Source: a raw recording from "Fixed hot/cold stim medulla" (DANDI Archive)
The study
Live larval zebrafish are imaged by two-photon microscopy while the water flowing past them is warmed and cooled, to ask how medulla (hindbrain) neurons represent hot and cold.

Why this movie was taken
It is one of many recordings; planes were recorded one after another, each during its own run of the same temperature sequence. This is plane index 2 of fish 85 (6 days post fertilisation, nac -/-; Elavl3-H2B:GCaMP6s). The indicator is in neuronal nuclei: each small spot is a nucleus, brighter when its neuron is active. One grey panel, 0-1068 s, 171 frames, each averaging 15 raw frames (6.3 s), so faster changes are blurred. Pixels 0.893 µm. Fixed contrast, light smoothing, no motion or bleaching correction; the focal plane may drift, and the picture may be rotated or mirrored. The field may include neighbouring regions; no structures are labelled. Approximate water temperature: 24.8 °C at start; 18.6 by 78 s; stepwise up, with small dips, to 34.2 by 224 s; about 32.3 until 319 s; 18.4 by 412 s, held to 497 s; 25.1 by 541 s, held to 626 s; 32.7 by 669 s, near 32 to 744 s; 25.4 by 809 s; 18.3 by 921 s; 29.1 by 1009 s; 25.4 by 1052 s; 29.3 at end.

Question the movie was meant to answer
Does nuclear fluorescence in this plane change with water temperature, and if so, where and when?

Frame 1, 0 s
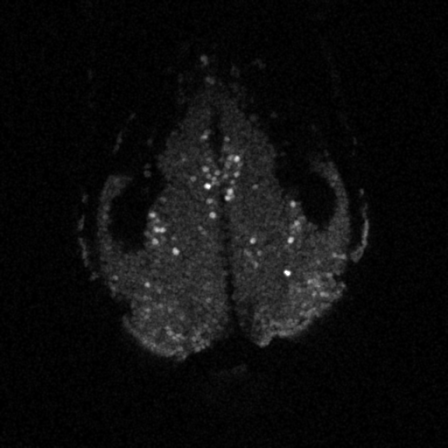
This plane cuts through the brain of a live zebrafish larva, probably mostly hindbrain: two halves joined along a dark midline, packed with neurons and tapering toward one end. The taper probably points toward the spinal cord, but nothing is labelled, so I leave the outer arcs and the lateral hollows unnamed. When a neuron fires, calcium enters its cell body and spreads into the nucleus, where H2B-anchored GCaMP6s brightens. Nuclear calcium rises and falls over seconds, so it reports sustained activity rather than single spikes. In other larval zebrafish work, trigeminal and somatosensory neurons that sense skin temperature feed hindbrain circuits, where some cells follow warmth, some cold, and others the change itself; these circuits help set swimming and turning. The coming cold and warm steps test for such responses here.

At the starting 24.8 °C, most nuclei form a dim, even background. A minority stand out: a cluster on both sides of the midline, a group near each lateral edge, and scattered single cells. The broad end is mottled and somewhat brighter along its border. The bright nuclei may be tonically active, or may simply carry more indicator; one frame cannot separate these, and no temperature response can yet be claimed.

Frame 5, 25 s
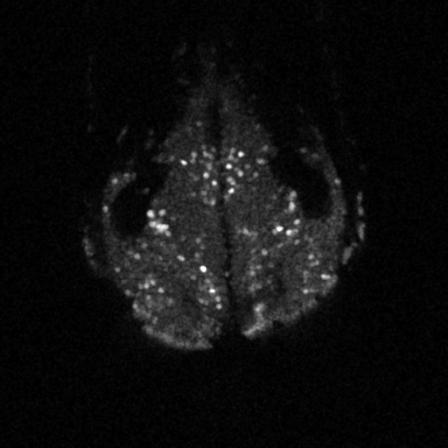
Neurons across both halves become more active together late in this interval, probably a shared input recruiting many scattered cells at once. Between 19 and 25 s, a file of nuclei lights up beside the midline toward the broad end, along with scattered nuclei in both halves, more of one lateral group and a few more cells in the cluster beside the midline toward the taper, while the dim background nuclei stay dark. The tissue outline holds steady over that step, so calcium entry explains this burst better than new cells coming into focus.

The earlier changes are less secure. Over the first 13 s the brain's outline and midline shift as the focal plane moves, so the opposite lateral cluster's brightening and the loss of single bright nuclei could partly reflect different cells being sampled.

The water is probably still near its starting 24.8 °C, with cooling about to begin, so falling temperature is not an obvious drive unless it reaches the fish slightly earlier than listed. Spontaneous activity, or activity around a swim attempt, could recruit cells just as widely.

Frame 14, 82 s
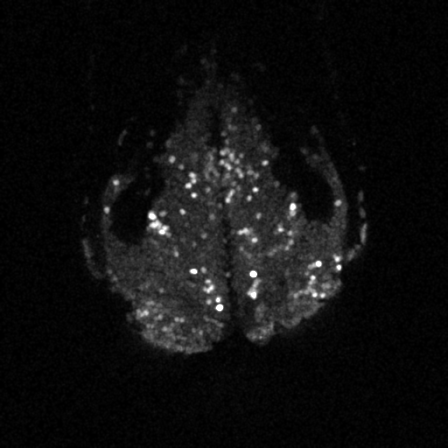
Neurons in the cluster on both sides of the midline toward the taper are recruited one after another as the water cools. About 6 of their nuclei are bright at 19 s, 12 at 31 s and 19 at 57 s, while the surrounding tissue barely changes, so sustained firing is probably loading these nuclei with calcium. The build-up begins near 24 °C and suits graded cold drive, although arousal could add to it. The early burst near the broad end, by contrast, does not persist: by 38 s most of that midline file and many scattered nuclei have dimmed.

A second recruitment, near the broad end, starts later and colder. One neuron beside the midline is faint at 44 s, brighter at 50 s and intense by 63 s. By 75 s, near the coldest point, files of nuclei are bright on both sides of the midline, and by 82 s a lateral group near the broad end has joined. Bilateral recruitment suggests input shared by both halves, possibly cold-driven, though the broad end's border changes after 63 s, so a focal shift may contribute. The lateral cluster beside one hollow, bright from early on, also roughly doubles its signal from 19 to 75 s, so it may gain some cold drive too.

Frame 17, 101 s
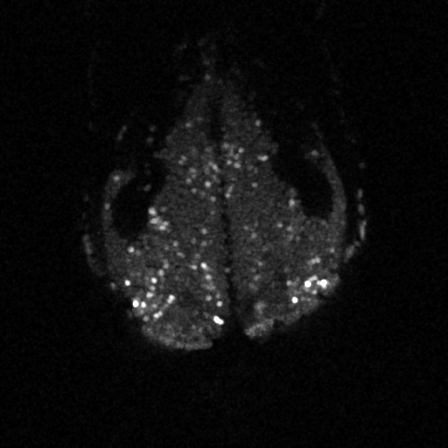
Activity passes from neurons beside the midline to groups at the lateral edges near the broad end, just as the water turns from its coldest point and begins to warm. Between 82 and 88 s, while the outline changes little, the lateral group that had begun to brighten flares into many intense nuclei, and a few neurons light up on the opposite side. Shared bilateral input probably drives both groups. Because the first side started around the turning point, it could be answering the onset of warming or the preceding cold with a delay.

The midline neurons near the broad end stay bright at 88 s, then fade; the most intense one is lost into the background by 101 s. The cluster toward the taper quietens over the same warming, from about 16 bright nuclei at 82 s to 6 at 101 s, when the water is near 24 °C, and the cluster beside one hollow dims too. Falling cold drive followed by slow nuclear calcium clearance would explain all three, but the midline and tissue texture shift after 88 s, so refocusing probably contributes, including to the new nuclei in one half.

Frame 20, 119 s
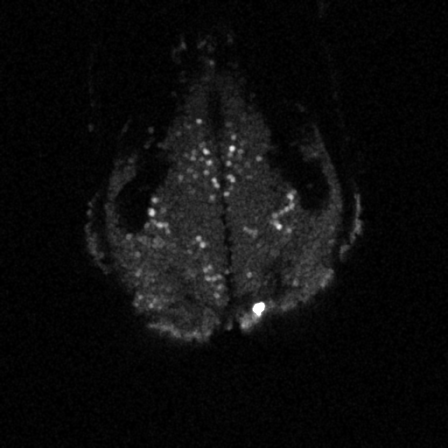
The lateral groups near the broad end fall quiet as warming slows and stops near 25 °C: on one side they peak at 88 to 94 s, several nuclei are still intense at 107 s, few at 113 s, and almost none stand out by 119 s. Ending activity with slow nuclear calcium clearance could produce this, and a brief response around the turning point fits better than firing that tracks warmth, since the water stays near 25 °C while they dim. However, the brain's outline and broad-end border keep changing, so some cells have probably left focus. A bright pair beside the midline vanishes within one 6 s step, faster than clearance alone easily explains.

Meanwhile, a chain of neurons beside one lateral hollow brightens by 119 s, roughly mirroring the cluster opposite, which is weaker than it was in the cold, and tight paired files near the taper become clearer. With the water no longer warming, these are probably cells newly in focus rather than cells gaining warm drive.

At the broad end, a faint patch becomes a saturated body larger than one nucleus by 113 s and stays so. It is probably a dense cell cluster coming into focus, though joint activation remains possible.

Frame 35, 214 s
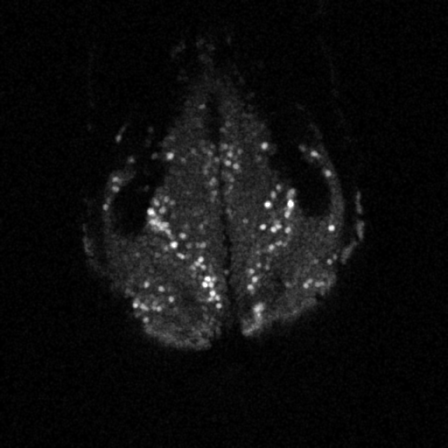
Neurons beside both lateral hollows are recruited together as the water warms toward about 34 °C. Only a short chain shines on each side through 138 s; by 151 s, near 28 °C, both groups have grown into clusters of many intense nuclei, and they stay active through 214 s. The focal plane still shifts, but at 182 s the outline and saturated body closely match 119 s while the clusters hold far more bright nuclei, so new activity is the better explanation. Sustained, bilateral firing suggests warm drive, although elapsed time or arousal could also contribute.

Recruitment later strengthens along oblique bands from these clusters toward the midline at the broad end, more strongly on one side by 214 s. The lateral-edge groups respond differently: they flare on both sides at 157 s and again from about 207 s, each time during a warming step, and are nearly silent from 176 to 201 s, when the water eases back and only begins to warm again. They therefore seem to follow warming rather than warmth, within the limits of the shifting focus.

The paired files near the taper brighten until 138 s, before the main warming, then dim as the water heats. The saturated body dims at 151 and 214 s as the outline shifts, supporting focus dependence.

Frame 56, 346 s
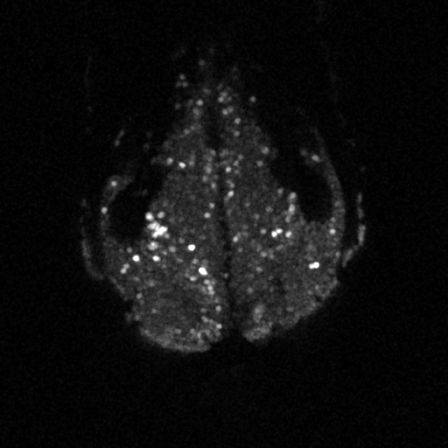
Neurons beside both lateral hollows keep firing through the warm plateau, then begin to lose activity unevenly as cooling starts. Both clusters stay intense from 239 to 302 s, so their response is sustained, as persistent warm drive would predict. By 346 s, when the water is probably near 28 °C, the cluster in the half holding the saturated body has thinned to a few bright nuclei, while its partner remains intense. Slow calcium clearance could delay the decline, but unequal refocusing is also possible.

The lateral-edge group bright at 214 s fades by 276 s despite continued warmth, which fits adaptation or a response to the warming itself.

As cooling begins, single neurons along one oblique band and a pair near the opposite lateral edge become intense, probably recruited by falling temperature. Many nuclei also appear toward the taper on both sides, but the tissue texture shifts and the saturated body fades after 276 s, so new cells entering focus may explain part of this.

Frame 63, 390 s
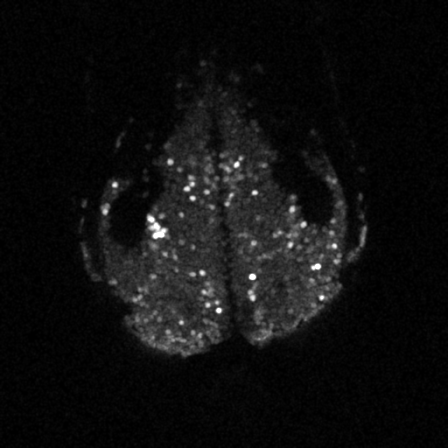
The water cools through about 28 to 22 °C, and neurons answer in two separate ways. From 346 to 358 s, with the outline nearly steady, files of nuclei brighten along the oblique bands and beside the midline in both halves, and cells between one hollow and the lateral edge join; most fade by 364 to 371 s. This short episode suits a swim attempt, arousal or a response to falling temperature better than firing that tracks cold.

A different set appears between 383 and 390 s, again in steady tissue, as the water reaches about 22 °C: one nucleus beside the midline near the broad end emerges from near background to intense, with neighbours in both halves. These lie where the midline files shone before 82 s, so cold drive is plausible. The cluster toward the taper also strengthens gradually from 371 to 390 s.

The core of one hollow-side cluster stays intense at 390 s, while its partner remains sparse. It was bright when hot and weak near 25 °C at 107 s, so neither simple warm drive nor constant activity explains it; it may mix warm- and cold-driven cells.

The nuclei nearest the tip of the taper and one bright oblique-band cell are lost between 364 and 377 s as the tissue texture shifts, so refocusing probably contributes.

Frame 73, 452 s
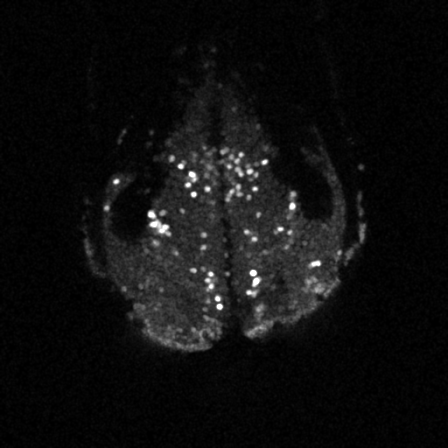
Neurons beside the midline near the broad end now fire through the cold itself: from 390 to 408 s, as the water nears 18.4 °C, their files become intense in both halves, and most stay bright through 440 s while the cold is held. The outline is nearly steady over that period, so sustained calcium entry explains this well. It resembles the rise before 82 s, so these cells probably have persistent cold drive, although arousal could contribute. The cluster toward the taper roughly doubles its signal from 390 to 421 s in the same steady tissue, so it probably shares that drive; the further crisp nuclei there after 440 s, when the broad-end outline shifts, may be newly in focus.

Other neurons adapt. Chains along the oblique bands brighten until about 415 to 421 s, then decline while the cold continues. Scattered nuclei at the broad end stay active from about 402 to 427 s and fade before the focal shift is complete.

The hollow-side core stays intense even now, and its partner on the opposite side strengthens between 402 and 421 s before fading, further weakening a purely warm drive for those cells.

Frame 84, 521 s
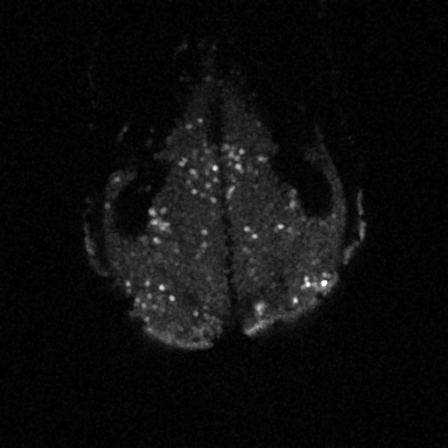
Neurons with cold drive switch off as warming begins, and a separate lateral population switches on. Midline files near the broad end stay intense in both halves through 496 s, though a few cells at the end of one file fade earlier, so most sustain firing through the cold hold with little adaptation. They weaken by 509 s and are lost by 521 s, when the water is probably near 22 °C, strengthening the case for persistent cold drive. The cluster toward the taper holds about 15 to 17 bright nuclei through 503 s and 9 by 521 s; the tissue texture is nearly constant over these seconds, so this too is mainly falling activity rather than refocusing.

Several lateral-edge nuclei light up on one side by 496 s, multiply by 509 s and are joined by scattered cells opposite by 521 s. This repeats the handover at 82 to 101 s, so these neurons probably respond to the onset of warming, or to release from cold, rather than to absolute warmth.

The hollow-side core dims as well, beginning around 490 to 496 s and continuing with the warming. It may be losing cold drive, but it was bright when hot, so cold alone cannot explain it.

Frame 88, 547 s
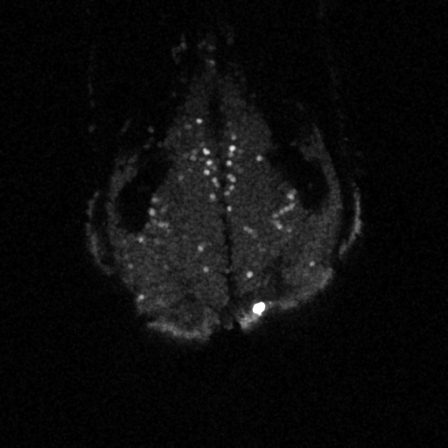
Neurons at the lateral edges fall quiet before warming ends: most dim between 521 and 528 s, one intense cell remains at 534 s, and almost none stand out by 540 s, as the water approaches 25 °C. The early dimming occurs while the outline is nearly steady, so it fits a brief response to warming onset or release from cold. At 528 s, scattered neurons along the oblique bands brighten in both halves, then mostly fade by 540 s, suggesting another short-lived recruitment.

After 534 s, refocusing probably dominates. The broad-end border draws in, the large body saturates again, and tight paired files line the midline near the taper, much as at 119 s. These files are therefore probably tonically active or indicator-rich cells re-entering the plane. Because a similar shift followed the earlier warming, tissue movement may itself be coupled to temperature, so recurrence alone is weaker evidence for thermal drive than I implied. The clearer hollow-side chain, opposite a thinning core, is equally uncertain.

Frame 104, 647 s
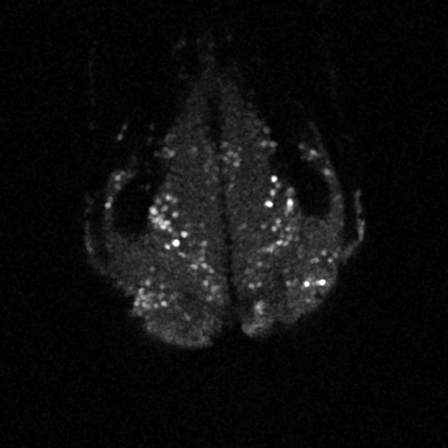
Neurons beside both lateral hollows are recruited again once warming resumes, after staying sparse through the 25 °C hold. Only short chains shine on each side through 628 s; by 647 s, with the water probably near 30 °C, both sides hold many intense nuclei, and oblique bands extend toward the midline at the broad end. This repeats the first warming and fits warm drive that becomes strong at roughly 28 to 30 °C. The core that also shone in the cold was weak throughout the hold, so it seems to fire away from 25 °C in either direction.

Lateral-edge groups flare earlier, on both sides, by 635 s near 27 °C, while the hollow-side clusters are still compact. Because this warming starts from 25 °C, release from cold is now a weaker explanation than warming itself. One or two edge nuclei had brightened before the ramp, however, during gradual tissue drift.

Refocusing accompanies the main change: the frame at 641 s is blurred by movement, and between 628 and 647 s the saturated body fades, the taper's paired files are largely lost and the broad-end border shifts. Some of the newly bright nuclei may therefore have entered the plane.

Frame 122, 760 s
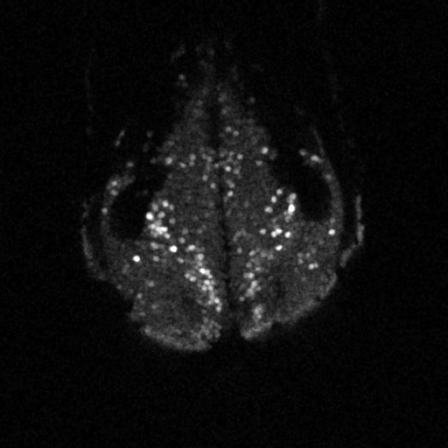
Neurons beside both lateral hollows keep firing through the warm hold: both clusters stay intense from 647 to 760 s, even as the large body brightens and fades around 704 s with a focal shift. This persistence supports sustained warm drive for much of the population, though not for the core that also shone in the cold.

Lateral-edge groups instead peak by 666 s and are mostly quiet by 685 s, while the water stays near 32 °C. Their response again fits warming itself, followed by adaptation, although drift may hasten the loss.

The midline end of one oblique band fires in repeated pulses rather than one lasting recruitment. Its nuclei are bright from 685 to 710 s, stronger at 729 s and densest at 741 s, fall back at 748 to 754 s, then flare again at 760 s, when the partner band joins most clearly. The tissue is nearly steady from 722 s on, so these are real changes in activity. Pulses occur both in the steady hold and after cooling begins near 744 s, so they fit spontaneous activity, arousal or swim attempts better than a response to falling temperature.

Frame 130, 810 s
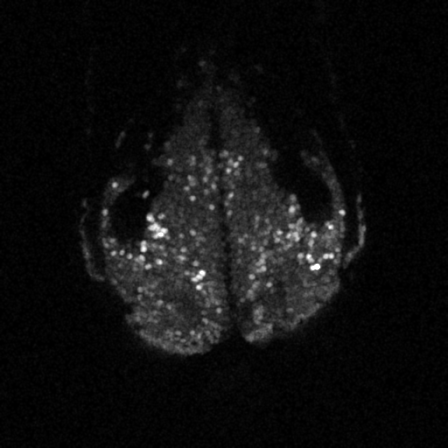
Warm drive fades unevenly as the water cools from about 30 to 25 °C: the hollow-side cluster in the half holding the large body thins steadily to a few nuclei by 785 s, while its partner keeps a bright core. The same asymmetry appeared in the first cooling, so a real difference between the populations is more likely than chance refocusing.

The oblique-band files mostly vanish between 760 and 766 s, early in cooling, so that recruitment was a brief event rather than a response building with cold. One band neuron and a pair near the opposite lateral edge then intensify and stay bright to 804 s, resembling the cells picked out at 346 s and strengthening the case for cooling drive.

By 810 s, neurons along the bands and in the lateral tissue next to both hollows ignite together within one step. These are not the edge groups that flare during warming, which lie nearer the broad end and stay quiet here; the lateral cells instead resemble those that joined the burst at 358 s. The ramp is just ending near 25.4 °C, so the stop of cooling, arousal or a swim attempt might drive them. Tissue texture shifts slightly, so refocusing may add cells.

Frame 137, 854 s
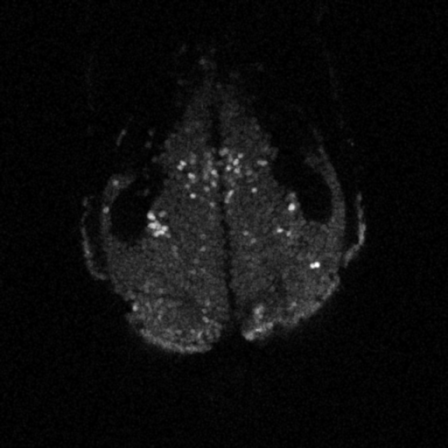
A brief, bilateral recruitment ends as the water levels off between about 25.4 and 24.4 °C. Band neurons and lateral cells next to the hollows are still active at 817 s, when new intense nuclei appear on both sides at the midline end of the oblique bands. Most have faded by 823 s. The hollow-side core and the pair near the opposite lateral edge stay bright, so losing focus cannot explain this, and clearance within one 6 s step is faster than I allowed at 119 s. Such a short shared event fits a swim attempt or arousal better than firing that tracks temperature.

The band neuron I linked to cooling fades too. The lateral-edge pair persists to 854 s although the water is hardly cooling, so falling temperature is not needed to keep it active. The hollow-side core dims slowly over the plateau. The midline files near the broad end remain quiet near 24.5 °C, consistent with a colder threshold.

By 854 s, scattered nuclei toward the taper brighten on both sides, most clearly in the half holding the core. This may be early cold drive, since this cluster also began to fill near 24 °C in the first cooling, but the tissue is drifting slowly and a focal contribution is possible.

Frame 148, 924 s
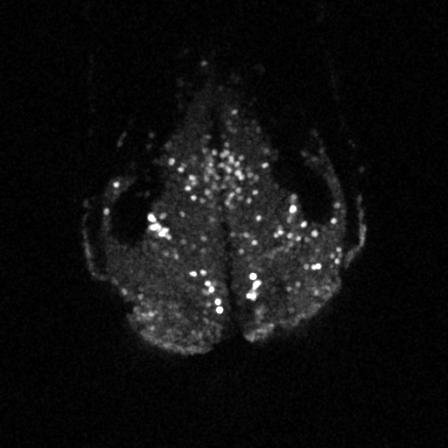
Two cold-driven populations are recruited in sequence as cooling resumes. The cluster beside the midline toward the taper fills first: about 10 bright nuclei at 867 s, 14 at 880 s and 16 by 886 s, near 22 °C. The files beside the midline near the broad end follow: one nucleus stands out at 892 s, small groups shine in both halves by 898 s near 21 °C, and intense files fill in through 911 to 924 s as the water falls to its minimum near 18.3 °C. The tissue is nearly unchanged from 867 to 911 s, so this third recruitment strongly supports persistent cold drive, with a warmer threshold for the taper cluster than for the files. The order matches the first cooling. A scatter of faint nuclei at 867 s is brief and separate.

The hollow-side core brightens gradually over the same cooling. Its rise in steady tissue argues against indicator content alone; it may mix cold- and warm-driven cells.

By 924 s, more neurons shine beside the opposite hollow and toward the lateral edge, as the water reaches its cold plateau. No warming has begun, so these cells are answering cooling, cold or something unrelated. The large body dims and taper nuclei differ at 924 s, so refocusing may contribute there.

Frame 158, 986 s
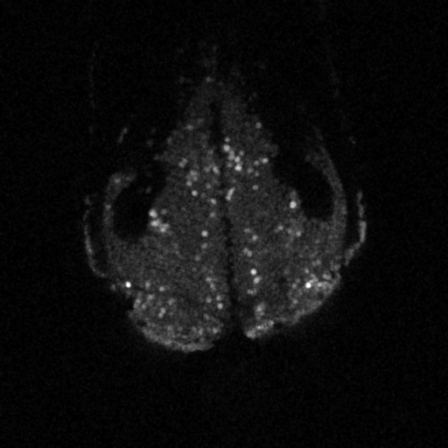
Cold-driven neurons fire through the held cold, then fall quiet together once warming starts. Midline files near the broad end stay intense in both halves through 974 to 980 s and are faint by 986 s; the cluster toward the taper drops from about 21 bright nuclei at 967 s to 6 at 986 s. The water is held near 18 °C until about 971 s and has reached only about 21 °C at 986 s, close to where the files switched on, so their on and off temperatures roughly agree. The same cells remain recognisable and the tissue texture changes little, so declining activity explains most of the dimming. The hollow-side core dims too.

Lateral-edge groups flare on both sides at 942 s and largely fade by 967 s while the midline files keep firing. The two populations are therefore separable. This flare falls within the steady cold, so edge neurons do not need listed warming; spontaneous activity or arousal may also recruit them. One side's edge cells brighten again at 980 to 986 s, at the true onset of warming.

Taper nuclei become crisper by 955 s, probably partly through refocusing. The hollow-side clusters show no warm recruitment yet, as expected at this temperature.

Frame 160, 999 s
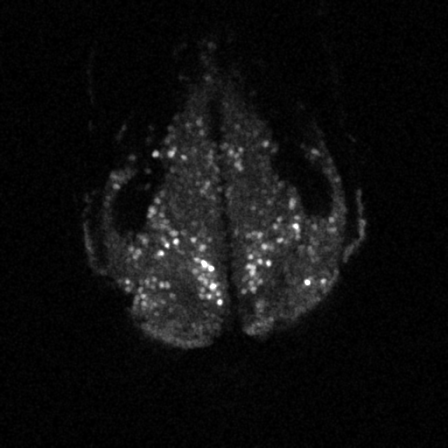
Neurons along both oblique bands ignite together as warming continues, most densely at the bands' midline ends. The remaining midline nuclei fade by 993 s, then dozens become intense within one 6 s step by 999 s, when the water is probably near 25 to 26 °C. Recruitment reaches the hollow-side clusters too, but more weakly. This resembles the pattern at 214 and 647 s, but the water is still cooler than the roughly 28 to 30 °C at which warm recruitment appeared before, and the abrupt bilateral onset suits a swim attempt or arousal, as at 817 s. A response to the rapid rise in temperature remains possible.

The burst occupies much of the territory of the cold-driven files, so position alone cannot assign a neuron to one population; some may respond to both.

Lateral-edge neurons act first, with a few intense cells on each side at 993 s, partly smeared along a scan line, possibly by brief movement. By 999 s, taper nuclei differ and the broad-end border has shifted, so refocusing probably adds some cells, especially near the taper.

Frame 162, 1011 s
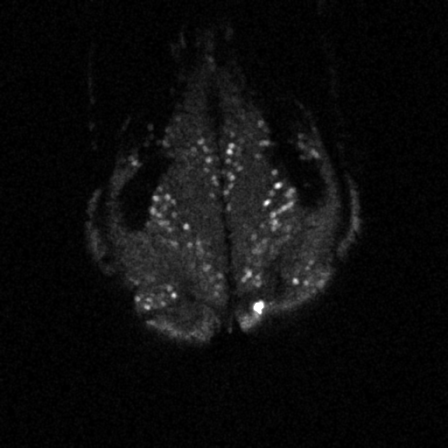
Neurons along the oblique bands stop firing almost as abruptly as they began, although warming is listed until 1009 s: the dense groups at the bands' midline ends are mostly faint by 1005 s and sparse by 1011 s. This short recruitment fits a swim attempt or arousal better than persistent warm drive, but the plane moves too, so some cells have probably left focus.

That movement resembles the shifts near 119 and 540 s. The large body reappears by 1005 s and saturates, then paired files sharpen along the midline near the taper by 1011 s. Its recurrence during a third warming from cold strengthens the link between temperature and tissue displacement.

Neurons beside both hollows remain bright in compact clusters, including two intense cells that persist from 1005 s in the half holding the large body. Early warm drive is possible, but similar short chains shone at a steady 25 °C. Lateral-edge groups are active on both sides at 1005 s, with more bright nuclei than at 999 s, and still show at 1011 s, where one intense cell dims; their response outlasts the bands' burst.

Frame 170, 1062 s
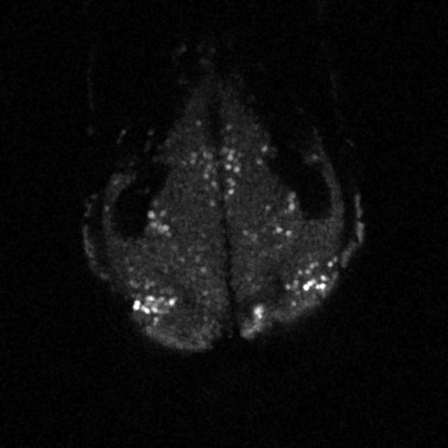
Lateral-edge neurons on both sides answer the renewed warming almost at once: their nuclei are faint at 1055 s, near 26 °C, and many are intense by 1062 s, when the water is probably near 28 °C. The midline files near the broad end are quiet beforehand, so release from cold is not needed. This strengthens the link to warming, although the outline shifts slightly and a flare at 942 s occurred without listed warming.

During the preceding cooling from about 29 to 25 °C, neurons beside both hollows shrink to compact chains, and they are still compact at 1062 s. In earlier warmings they grew only near 28 to 30 °C, after the edges, so a higher temperature threshold or slower drive would both explain the lag.

The loss of two intense hollow-side cells by 1030 s is less secure, because the large body enlarges and different taper nuclei appear. The plane largely returns by 1055 s, with paired files back along the midline, so those taper changes are probably refocusing rather than temperature responses.

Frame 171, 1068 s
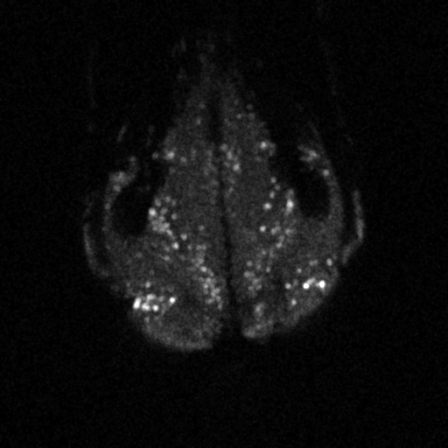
Neurons beside both hollows join the response one step after the lateral edges, as the water reaches about 29 °C. Their compact chains grow into larger clusters, and recruitment extends along both oblique bands to dense groups beside the midline at the broad end, which were near background at 1062 s. Lateral-edge cells stay intense, though several fainter ones dim. The same order appeared at 635 to 647 s, so warming probably recruits the edges first and the warm-driven clusters at a higher temperature.

The large body and the taper's paired files fade in the same step, as at 647 s, so refocusing probably adds some cells. The recording ends before persistence can separate warm drive from a brief arousal or swim-related burst.

Overall, this plane probably holds two sustained cold-driven groups, the cluster toward the taper and the midline files near the broad end; sustained warm-driven hollow-side clusters, with one core active at both extremes; and transient edge groups linked mainly to warming. The bands are mixed, and temperature-coupled tissue movement is the main caveat.

